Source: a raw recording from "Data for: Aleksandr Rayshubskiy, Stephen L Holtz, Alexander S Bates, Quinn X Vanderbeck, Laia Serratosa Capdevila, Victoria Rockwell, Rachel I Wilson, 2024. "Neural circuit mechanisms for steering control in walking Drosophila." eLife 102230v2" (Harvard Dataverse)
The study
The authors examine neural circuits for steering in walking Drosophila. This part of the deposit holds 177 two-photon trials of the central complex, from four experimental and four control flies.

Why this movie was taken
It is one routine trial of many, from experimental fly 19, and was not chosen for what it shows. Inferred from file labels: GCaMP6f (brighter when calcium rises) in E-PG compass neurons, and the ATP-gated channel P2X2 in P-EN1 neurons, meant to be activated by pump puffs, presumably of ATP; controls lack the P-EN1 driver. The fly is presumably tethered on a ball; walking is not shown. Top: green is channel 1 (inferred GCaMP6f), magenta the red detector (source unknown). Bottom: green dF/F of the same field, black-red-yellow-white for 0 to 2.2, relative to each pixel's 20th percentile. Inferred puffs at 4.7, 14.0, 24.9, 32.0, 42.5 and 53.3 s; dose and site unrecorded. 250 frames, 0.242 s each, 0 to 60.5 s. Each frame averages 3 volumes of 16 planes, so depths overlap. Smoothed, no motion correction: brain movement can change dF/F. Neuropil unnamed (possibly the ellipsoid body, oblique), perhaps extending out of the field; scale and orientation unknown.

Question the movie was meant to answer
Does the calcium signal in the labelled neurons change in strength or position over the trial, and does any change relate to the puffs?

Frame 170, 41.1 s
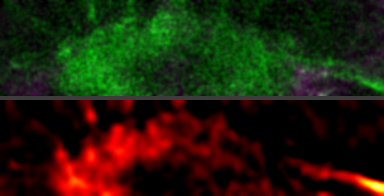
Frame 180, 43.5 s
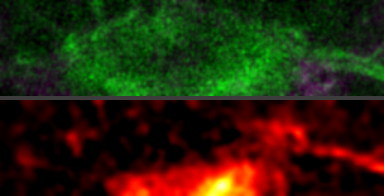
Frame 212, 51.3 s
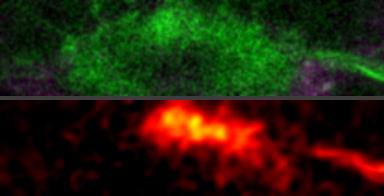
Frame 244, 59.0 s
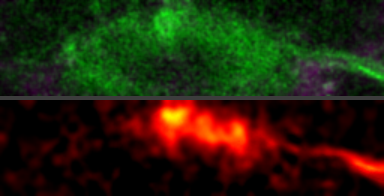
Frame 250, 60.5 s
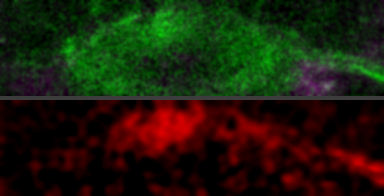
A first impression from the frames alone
The E-PG bump appears to jump, with old and new sites active together, rather than travel. Seen: at 53.5 s activity lies on the upper arc, leaning toward the far flank. My notes record that at 53.7 s a new patch lights on the lower arc's process side while the upper arc still glows, and that by 53.9 s the new site exceeds the scale and the old one is nearly empty. Raw GCaMP6f peaks at 54.4 s, and the bump is back on the upper arc by about 55.2 to 55.4 s. Established: strong local drive to a ring attractor can create a second bump that wins through inhibition, whereas P-EN velocity input normally slides the bump. Inference: P-EN1 stimulation may impose a location here. Weak activity on the process-side flank at 53.7 s leaves room for a fast slide, and slow GCaMP6f decay could make the two sites seem active together.

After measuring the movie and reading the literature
Puffs send the compass bump to one place
In 13 of 15 testable puffs the spot of activity in the fly's brain compass moved within about 0.75 s to a place typical of that fly, as the authors report; whether it jumped or slid very fast after the puff in question cannot be told from one quarter-second frame.

Whether the spot jumps or slides cannot be decided here: it rests on one event and one averaged frame, and the test that could be run lacks power.

The fly's compass neurons (E-PG) carry one spot of activity on a ring that stands for heading. P-EN1 cells normally push it round as the fly turns. Here puffs excite P-EN1 cells, and the first reader saw the spot seem to jump after the sixth.

The event is real. Until frame 221 the spot is on the upper arc. Frame 222 (53.5 s) has two lobes, at about 75 and 330 deg, and by frame 223 nearly all activity is at 315 deg on the lower process-side arc. It then travels back over the process flank by 55.2 s. The two-lobed frame is the clearest in five usable movies (delta-BIC 42.6). Sideways motion is at most half a pixel and saturation slight; depth motion is not excluded.

That puffs move the spot is well supported. The ring brightens after 19 of 19 experimental puffs in four flies, and by no more than at random times in one control. Of 15 puffs starting at least 45 deg away, 13 bring the spot within 30 deg of that fly's usual landing place. This very event is one of the two misses, 55 deg off at 0.75 s, and fly19's landings spread over 240-330 deg. The control had only two testable puffs (one relocated, dim), so causation by P-EN1 rests on the paper, which reports bump jumps, rare in controls, to 'the same location in every trial'.

How the spot gets there is open. An unmoved old spot plus a new one fits poorly (chi2 105.6). Two free peaks (17.0) and one spot sweeping over the process side (14.9, more parameters) fit about equally. Flank activity above any mix of neighbouring frames, and a fit gap larger than in 12 simulated jumps, lean toward a slide. Two bins of the old spot's far edge dim unusually fast, which leans toward a jump. Averaging 0.24 s could make one moving spot look like two. In the same movie, puffs finding the spot near 180 deg are followed by visible travel through the lower arc.

The nearest opened paper is the source itself (PMC12279373). A switch from sliding to jumping beyond about 90 deg is described for direct stimulation of compass cells (second-hand, PMC9286743). All that would be new is the same switch under P-EN1 drive, shown at best once. Single volumes at about 12 per second would settle it.

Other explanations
1. Fast slide through the process flank, blurred by the 0.24 s average: about 55%. For: flank residual in frame 222 of 0.32-0.41 at 15-75 deg above a mix of frames 221 and 223, bin noise 0.08-0.10; slide chi2 14.9 against 17.0 for two peaks, with more parameters; the gap on a coarser grid, 3.2, lies above all 12 simulated jumps (-1.7 to 2.4) and inside simulated slides (-0.3 to 6.0). Against: best fit needs a dwell, then 135 deg in about 0.1 s.
2. True two-site jump: about 45%. For: largest delta-BIC; two bright bins (about 127 and 142 deg) fall to 0.23 of their value in one frame, at the 1st percentile (0.24) of bright bins; start-to-landing distance near 165 deg. Against: unmoved old plus new site fits badly (chi2 105.6, worse than one broad peak, 98.4); the old bump must also shift about 55 deg (chi2 22.0).
3. Slide by the far side and bottom: disfavoured (25.2).
4. Slow GCaMP6f decay alone: unlikely, since the old lobe moves; not deconvolved.
5. Averaging: could by itself make one moving peak look like two. Depth projection and the cropped lower arc could distort the shape.
6. xy motion or saturation: rejected; depth motion not excluded.
7. Coincidence: unlikely for relocation, but lenient two-peak frames also occur away from puffs (29 of 223 main, 16 of 204 control).

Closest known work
Nearest, opened: PMC12279373, the source paper. Same: puff, jump, fixed landing site, return, control. Left as new: only the one-frame question of jump or slide, which is undecided.
PMC9286743 (opened, passages): model reproducing Kim 2017 E-PG optogenetics; shifts beyond about 90 deg start at the new site before the old one vanishes, smaller ones slide. Differs: heading cells stimulated, not P-EN1.
PMC5306390 (opened, passages): spiking model; bump slides or jumps to a cue.
PMC5440168 (opened, passages): P-EN excites E-PG; passages read show no stimulated jump.
PMC10881397 (opened, passages): P2X2/ATP in the bridge, but PFL2 cells.
PMC10881393 (opened, passages): heading-to-goal circuit; no P2X2 jump found.
Green et al. 2019 (cited by the source) and Kim et al. 2017: not found, not read.

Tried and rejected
Population-vector speed: other steps over 100 deg occur away from puffs, but the ring is dim and diffuse there. Lenient two-peak counts: inflated by noisy, cropped bottom wedges. Same-fly no-puff control: trial 11 has no image; trial 32 and control trial 10 could not be opened after five opens. Frame 222 as frames 221 + 223: poor fit. Simulation of the slide/two-peak test: jump median -0.1, slides 0.6-1.0, overlapping, so it cannot decide. Unaveraged volumes are not available here.

